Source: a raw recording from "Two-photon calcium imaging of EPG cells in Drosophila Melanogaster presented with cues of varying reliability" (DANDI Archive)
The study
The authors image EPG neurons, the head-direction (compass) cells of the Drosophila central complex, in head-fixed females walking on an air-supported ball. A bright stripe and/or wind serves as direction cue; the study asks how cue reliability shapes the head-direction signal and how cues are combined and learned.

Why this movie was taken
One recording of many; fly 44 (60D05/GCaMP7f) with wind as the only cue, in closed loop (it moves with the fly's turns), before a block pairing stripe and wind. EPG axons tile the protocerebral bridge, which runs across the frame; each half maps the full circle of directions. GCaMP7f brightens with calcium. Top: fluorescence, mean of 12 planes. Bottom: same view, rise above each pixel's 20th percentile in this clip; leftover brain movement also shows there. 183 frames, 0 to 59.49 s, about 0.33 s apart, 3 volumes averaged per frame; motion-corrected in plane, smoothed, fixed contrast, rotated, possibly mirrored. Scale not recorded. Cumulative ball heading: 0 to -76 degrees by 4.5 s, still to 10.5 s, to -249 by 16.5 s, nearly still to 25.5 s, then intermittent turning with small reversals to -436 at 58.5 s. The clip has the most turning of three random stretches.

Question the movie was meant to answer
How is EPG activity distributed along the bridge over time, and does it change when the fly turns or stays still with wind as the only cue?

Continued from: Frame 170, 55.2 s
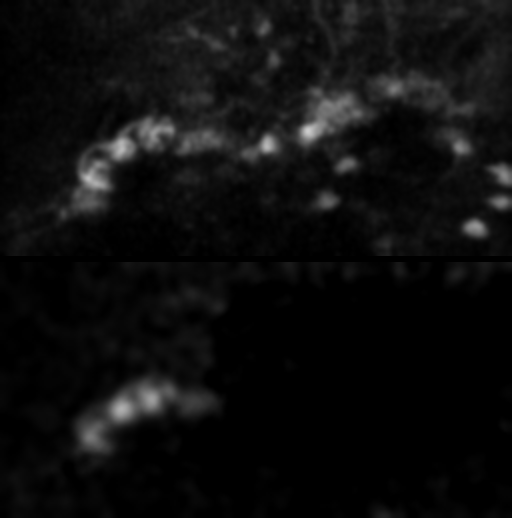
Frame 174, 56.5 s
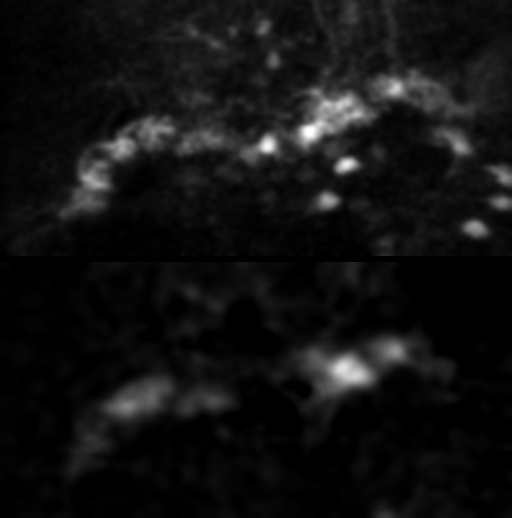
The compass bump first leans back, then advances onward again. From 55.2 to 55.9 s the first half loses EPG calcium in its inner glomerulus and gains it toward its outer tip, a small backward step of less than one glomerulus. By 56.5 s the outer glomeruli have faded and the inner one is active again. The other half's copy leads with its inner glomeruli next to the midline at 55.9 s, then drains from them and builds outward into the middle ones.

The ball record shows about 15 degrees of slow onward turning from 54.0 to 57.0 s and no reversal, so the advance fits PEN drive, while the backward step may be a delayed response to the reversal before 54.0 s or spontaneous drift. Broad inhibition probably clears the trailing flank.

The other half's innermost activity is back by 55.6 s, which supports an imaging fault at 55.2 s. Its middle and outer glomeruli, however, stay darkened to about 55.9 s and recover progressively toward the outer end, so growth there is partly the fault clearing. The first half, which was unaffected, shows the same advance, so the shift itself is probably real.

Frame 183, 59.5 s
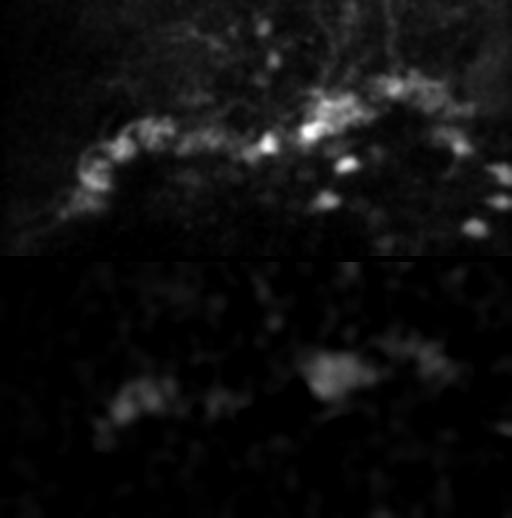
The compass bump takes a further onward step, wavers, and weakens. By 57.2 to 57.5 s EPG calcium has strengthened in the first half's next inner glomerulus and extended across the other half's middle glomeruli, while the old groups stay active, so both copies advance and widen. Onward PEN drive is probably recruiting the leading flank before inhibition clears the rest, although the ball turns only about 10 degrees from 55.5 to 57.0 s. At 57.9 s both copies briefly slip back about one glomerulus, and at 58.2 s they return. By 59.5 s the leading flank is faint in both halves and the whole signal is low. The ball hardly moves from 57.0 to 58.5 s, where the record ends, so lower self-motion drive may explain the fading, and the slips do not reflect a sustained turn.

Since the 16.5 to 25.5 s pause, ball heading has changed by about 187 degrees, and the bump has wrapped and moved onward by about 210 to 230 degrees, or nearly five glomeruli. That fits wind-only tracking, though loosely, given the jumps and retreats in between.

The round spot just beyond the midline is bright at 57.5 s, so its tuning is still unclear.

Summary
EPG neurons carry the fly's heading as one calcium bump, repeated in each bridge half. In other work, recurrent excitation and broad inhibition confine it, PEN neurons shift it with turns (PMC5440168), and sensory cues through ring neurons anchor it. Here both copies shifted together and wrapped between inner and outer glomeruli, as expected.

The bump faded close to clip baseline after the 4.5 s stop and returned at its old place by 11.4 s. It stayed there through most of the next turn, then switched to the opposite side of the circle between about 15 and 17.7 s, and persisted through the 16.5 to 25.5 s pause. It shifted onward at 27 s, moved back, and passed through a bridge-wide spread at 30.7 s to a short-lived heading at 31.4 s. By 35.6 s it straddled the wrap-around point, and from 38 to 42.5 s it advanced onward. It then stepped back and forth among neighbouring glomeruli, furthest onward near 42.5, 47.7, 53 and 57.2 s, and was weak at 59.5 s.

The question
The movie answers it partly. EPG activity usually forms matched bumps, but they broaden at 2.6 and 30.7 s. The bump holds in place from 17.7 to 24.2 s and from 46.7 to 49.5 s while the fly is nearly still, and moves mainly around turns. Strength does not simply follow movement: the brightest glomeruli lost nearly 90% of their rise within about seven seconds of the first stop, but only about 40% in the second.

Tracking is real but loose. The 175-degree turn ending at 16.5 s moved the bump about half the circle, two to three seconds late, and the later 187 degrees moved it about 210 to 230 degrees. The offset between bump and ball stayed within about 45 degrees at 0 to 4.5, 17.5 to 26, 35 to 38 and 46 to 58 s, but strayed by 80 to 140 degrees in between. In one recording of the same fly with a bright stripe, the bump moved more smoothly and its offset was steadier. Without a windless comparison, wind's own contribution remains unknown. Brain movement and the 55.2 s fault also limit single frames.

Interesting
1. Bump strength differed between two stops (8.8 to 9.8 s versus 17.7 to 24.2 s). Arousal, forward walking or recent turning might set EPG gain. I am fairly sure of the difference, not its cause. Compare many stops with leg movement, forward speed and a second, calcium-insensitive marker.

2. Large shifts passed through broad activity (15 to 17, 30.7 and 37.3 s), whereas 40.5 to 42.5 s advanced between neighbours. Under wind alone the network may hold an old heading and then switch by handover, rather than rotate smoothly. Confidence is moderate to low, since volume averaging, GCaMP7f decay and brain movement can blur fast travel. Image the ellipsoid body faster, alongside PEN activity, and test after altering inhibition.

3. Advances were followed by retreats (29.4, 43.1, 54.3 s). Only the last matches a recorded reversal, of about 35 degrees; in the others the ball barely moved or kept turning onward. Wind input may pull the bump toward learned offsets, or a weakly anchored bump may drift. I am confident of the retreats, unsure of the cause. Record ball heading at every frame, then remove wind, rotate it independently, or silence wind-sensitive ring neurons.

